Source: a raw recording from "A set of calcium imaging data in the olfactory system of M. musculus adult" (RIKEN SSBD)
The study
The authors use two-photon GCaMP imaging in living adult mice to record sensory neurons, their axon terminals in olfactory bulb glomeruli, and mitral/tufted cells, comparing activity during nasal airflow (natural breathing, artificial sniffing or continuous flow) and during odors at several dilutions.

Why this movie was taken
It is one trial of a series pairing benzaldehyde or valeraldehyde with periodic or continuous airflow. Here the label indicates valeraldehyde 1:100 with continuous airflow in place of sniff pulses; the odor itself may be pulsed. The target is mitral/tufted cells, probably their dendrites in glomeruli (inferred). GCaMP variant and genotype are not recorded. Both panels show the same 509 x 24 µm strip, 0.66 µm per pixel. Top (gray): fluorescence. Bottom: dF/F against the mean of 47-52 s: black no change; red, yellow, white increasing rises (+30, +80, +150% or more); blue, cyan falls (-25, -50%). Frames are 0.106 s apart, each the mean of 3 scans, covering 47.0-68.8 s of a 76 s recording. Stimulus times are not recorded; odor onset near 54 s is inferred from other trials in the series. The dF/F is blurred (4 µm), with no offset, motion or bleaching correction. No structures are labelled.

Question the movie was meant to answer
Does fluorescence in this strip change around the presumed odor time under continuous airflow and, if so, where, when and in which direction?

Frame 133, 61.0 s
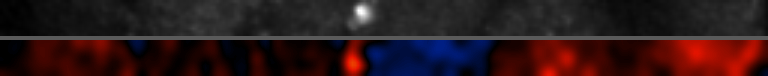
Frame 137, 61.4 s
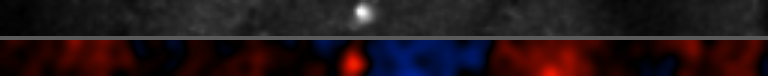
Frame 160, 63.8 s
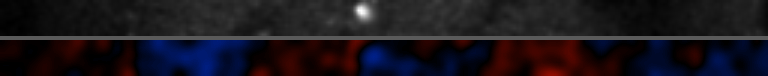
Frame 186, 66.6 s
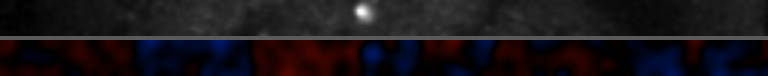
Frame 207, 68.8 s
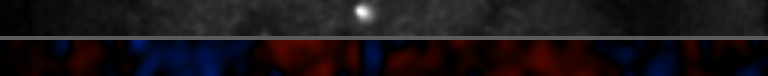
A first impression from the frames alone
After the odor the map looks like a faint inverse of the odor map. Frames show that at 63.2 s, and more weakly to 65.0 s, the previously excited domains are at or below baseline. The stretches silent or low during the odor are raised: the near end, the neuropil before the compact body and the neuropil between the strong domains. Many sign changes fall on the odor-domain borders. The notes describe each piece separately, but the complementary pattern as a whole is not described. Inference: a network after-effect (post-excitatory suppression plus rebound of inhibited glomeruli) that could carry a seconds-long negative trace of the last odor. Alternatives: stronger bleaching of calcium-bound GCaMP or vessel dilation in active domains (explains only dips), or a focus change across glomerular borders.

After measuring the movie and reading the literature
Valeraldehyde leaves a partly reversed glomerular pattern
In two repeats with valeraldehyde, three olfactory-bulb patches that had been quiet or dimmed rose by about 5-25% after the odor and one of the lit patches dipped briefly below rest, but dips in the other lit patches are within possible drift and benzaldehyde left no such reversed pattern.

What went against the claim comes first. An inverse after-map appears in 2 of 2 valeraldehyde trials but 0 of 4 benzaldehyde trials. Within valeraldehyde, its negative half is weak: once pre-odor drift is extrapolated, only one of three driven regions clearly falls below rest. The necessary controls (blank air, a z-stack, a reference label, airflow log) do not exist here, and odor is confounded with trial order.

What is seen: valeraldehyde divides the strip into glomerulus-sized regions. D and F are strongly excited, B is driven by the first sniff and then weakly, A and C dim, and E hardly changes. When the odor ends near 60.7 s, A, C and E rise above rest for seconds in both trials (raw +9 to +23% at 62.6-66 s; drift-corrected +7 to +15%). D drops through rest to -8 and -17% (corrected, 61.3-62.6 s) and recovers within about 4-5 s. F drains slowly, and its late dip, like B's, is within drift error. The uncorrected odor and after profiles correlate at -0.65 and -0.81, against -0.16 and -0.30 before the odor; detrended both give -0.67. The two after-maps correlate at 0.93. With only six regions exact p is 0.12 and 0.05, and in this movie the earlier and later windows do not pass the shift test.

Could processing have made it? Single plane, three-scan averages, gamma and blur cannot by themselves raise whole regions at odor end; the movie's own dF/F panel agrees in sign, and black-level errors do not change the result. The missing drift correction does matter, chiefly for B, F and E in trial 84. Synthetic shifts and blur change regions by at most 5%. Texture does change in F and part of E, so a true axial focus shift is unlikely but not excluded.

After benzaldehyde, suppressed B stays 45-50% low while driven F (continuous) or D (periodic) stays high. The proposed rule, a negative trace of the last odor, is therefore not general.

The simplest account, inferred, is local rebound or offset excitation in quiet regions plus undershoot in a driven one. E lacks clear prior suppression, so simple rebound does not cover it. Circuit inhibition, cell type and function are untested. Rebound after inhibition and glomerular OFF responses are already reported in mouse (PMC3578271); tufted-cell rebound is cited as known (PMC8127944). What remains is a two-trial spatial description. The source paper and a remembered odor-afterimage paper could not be read, so novelty is low and uncertain.

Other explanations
1. Focus or sideways shift: 5% as main cause. For: body centroid moves about 1.1-1.7 display px (biased by a neighbouring body that brightens); texture correlation falls in E (0.78-0.87) and F (0.30-0.36). Against: A-D keep 0.91-0.96; synthetic shifts up to 4 px sideways and 2 px vertically change region means by at most 1-5%, and blur by at most 1.6%, against rises of 9-24%; shift plus blur terms explain none of the change. These do not mimic new tissue entering focus, so a real axial shift is not excluded without a z-stack.
2. Slow drift: 10% as the cause of the whole pattern, but about 70% likely to account for much of the B and F dips. 84's E drifts +11%/10 s before odor, so its rise shrinks from +23 to +7% and by 66-68.9 s is -2%; 84's pre-odor map already leans negative (rho -0.30, detrended -0.17). 85's B dip disappears on correction. A and C survive in both trials, E in 85.
3. Bleaching or vessel dilation: 4%. Could lower driven regions; cannot raise A, C, E.
4. Airflow change at odor end: 10% as contributor. The 1.6 Hz line is present only during odor in both valeraldehyde trials, so airflow or odor was pulsed then. An odor-independent flow effect should leave one map; continuous benzaldehyde after-maps correlate only 0.04-0.25 with valeraldehyde ones.
5. Trial order: odors lie in file-number blocks (80-83, 84-85), so odor difference is confounded with order; not testable here.
6. Sensory-neuron or calcium-extrusion undershoot for D: plausible, cannot tell. 7. Offset response in E without inhibition, or suppression masked by neighbours' scattered light: plausible, cannot tell.

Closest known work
Nearest opened: PMC3578271 (passages), mouse two-photon calcium imaging and recordings. Juxtaglomerular neurons inhibited by odor resume firing and 4 of 7 overshoot at odor end; of 91 responding glomerular regions 11% were inhibited and 2% had OFF responses. Same: inhibition then rebound, glomerular offset responses. Differs: juxtaglomerular cells, no after-map compared with the odor map. Left as new: only the side-by-side spatial comparison, in two trials of one odor.
PMC8127944 (passages opened): mitral/tufted glomeruli; cites Cavarretta 2018 for inhibition inducing excitatory rebound in tufted cells; onset and offset excluded from main analysis.
PMC5955882 (Cavarretta 2018; not opened, seen in search): model.
PMC11908152 (passages opened): mitral/tufted glomeruli excited or suppressed with concentration; no after-effect in passages read.
PMC4585128 (not opened, search): glomerular habituation after 30 s odor.
PMC4219419, PMC13116878 (passages opened): no inverse after-map in passages read. PMC8275716 (opened): no match for offset terms.
From memory only, not retrieved: Patterson, Lagier and Carleton, PNAS 2013, odor afterimages; weighs against novelty.

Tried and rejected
Pulse-coupling estimate of scattered light: unreliable, negative coefficients because pulse phases differ. First registration script failed on a library option; replaced by shift matching. Body centroid not trusted as motion gauge. Bins are not independent, so shift and exact six-region tests are given instead. Black-level offsets of +-0.01 do not change the sign in any trial (85: -0.55 to -0.58; 84: -0.83 to -0.84; region A excluded). The valeraldehyde after-map is not a fixed inverse: benzaldehyde odor maps correlate positively with it (0.20-0.59).

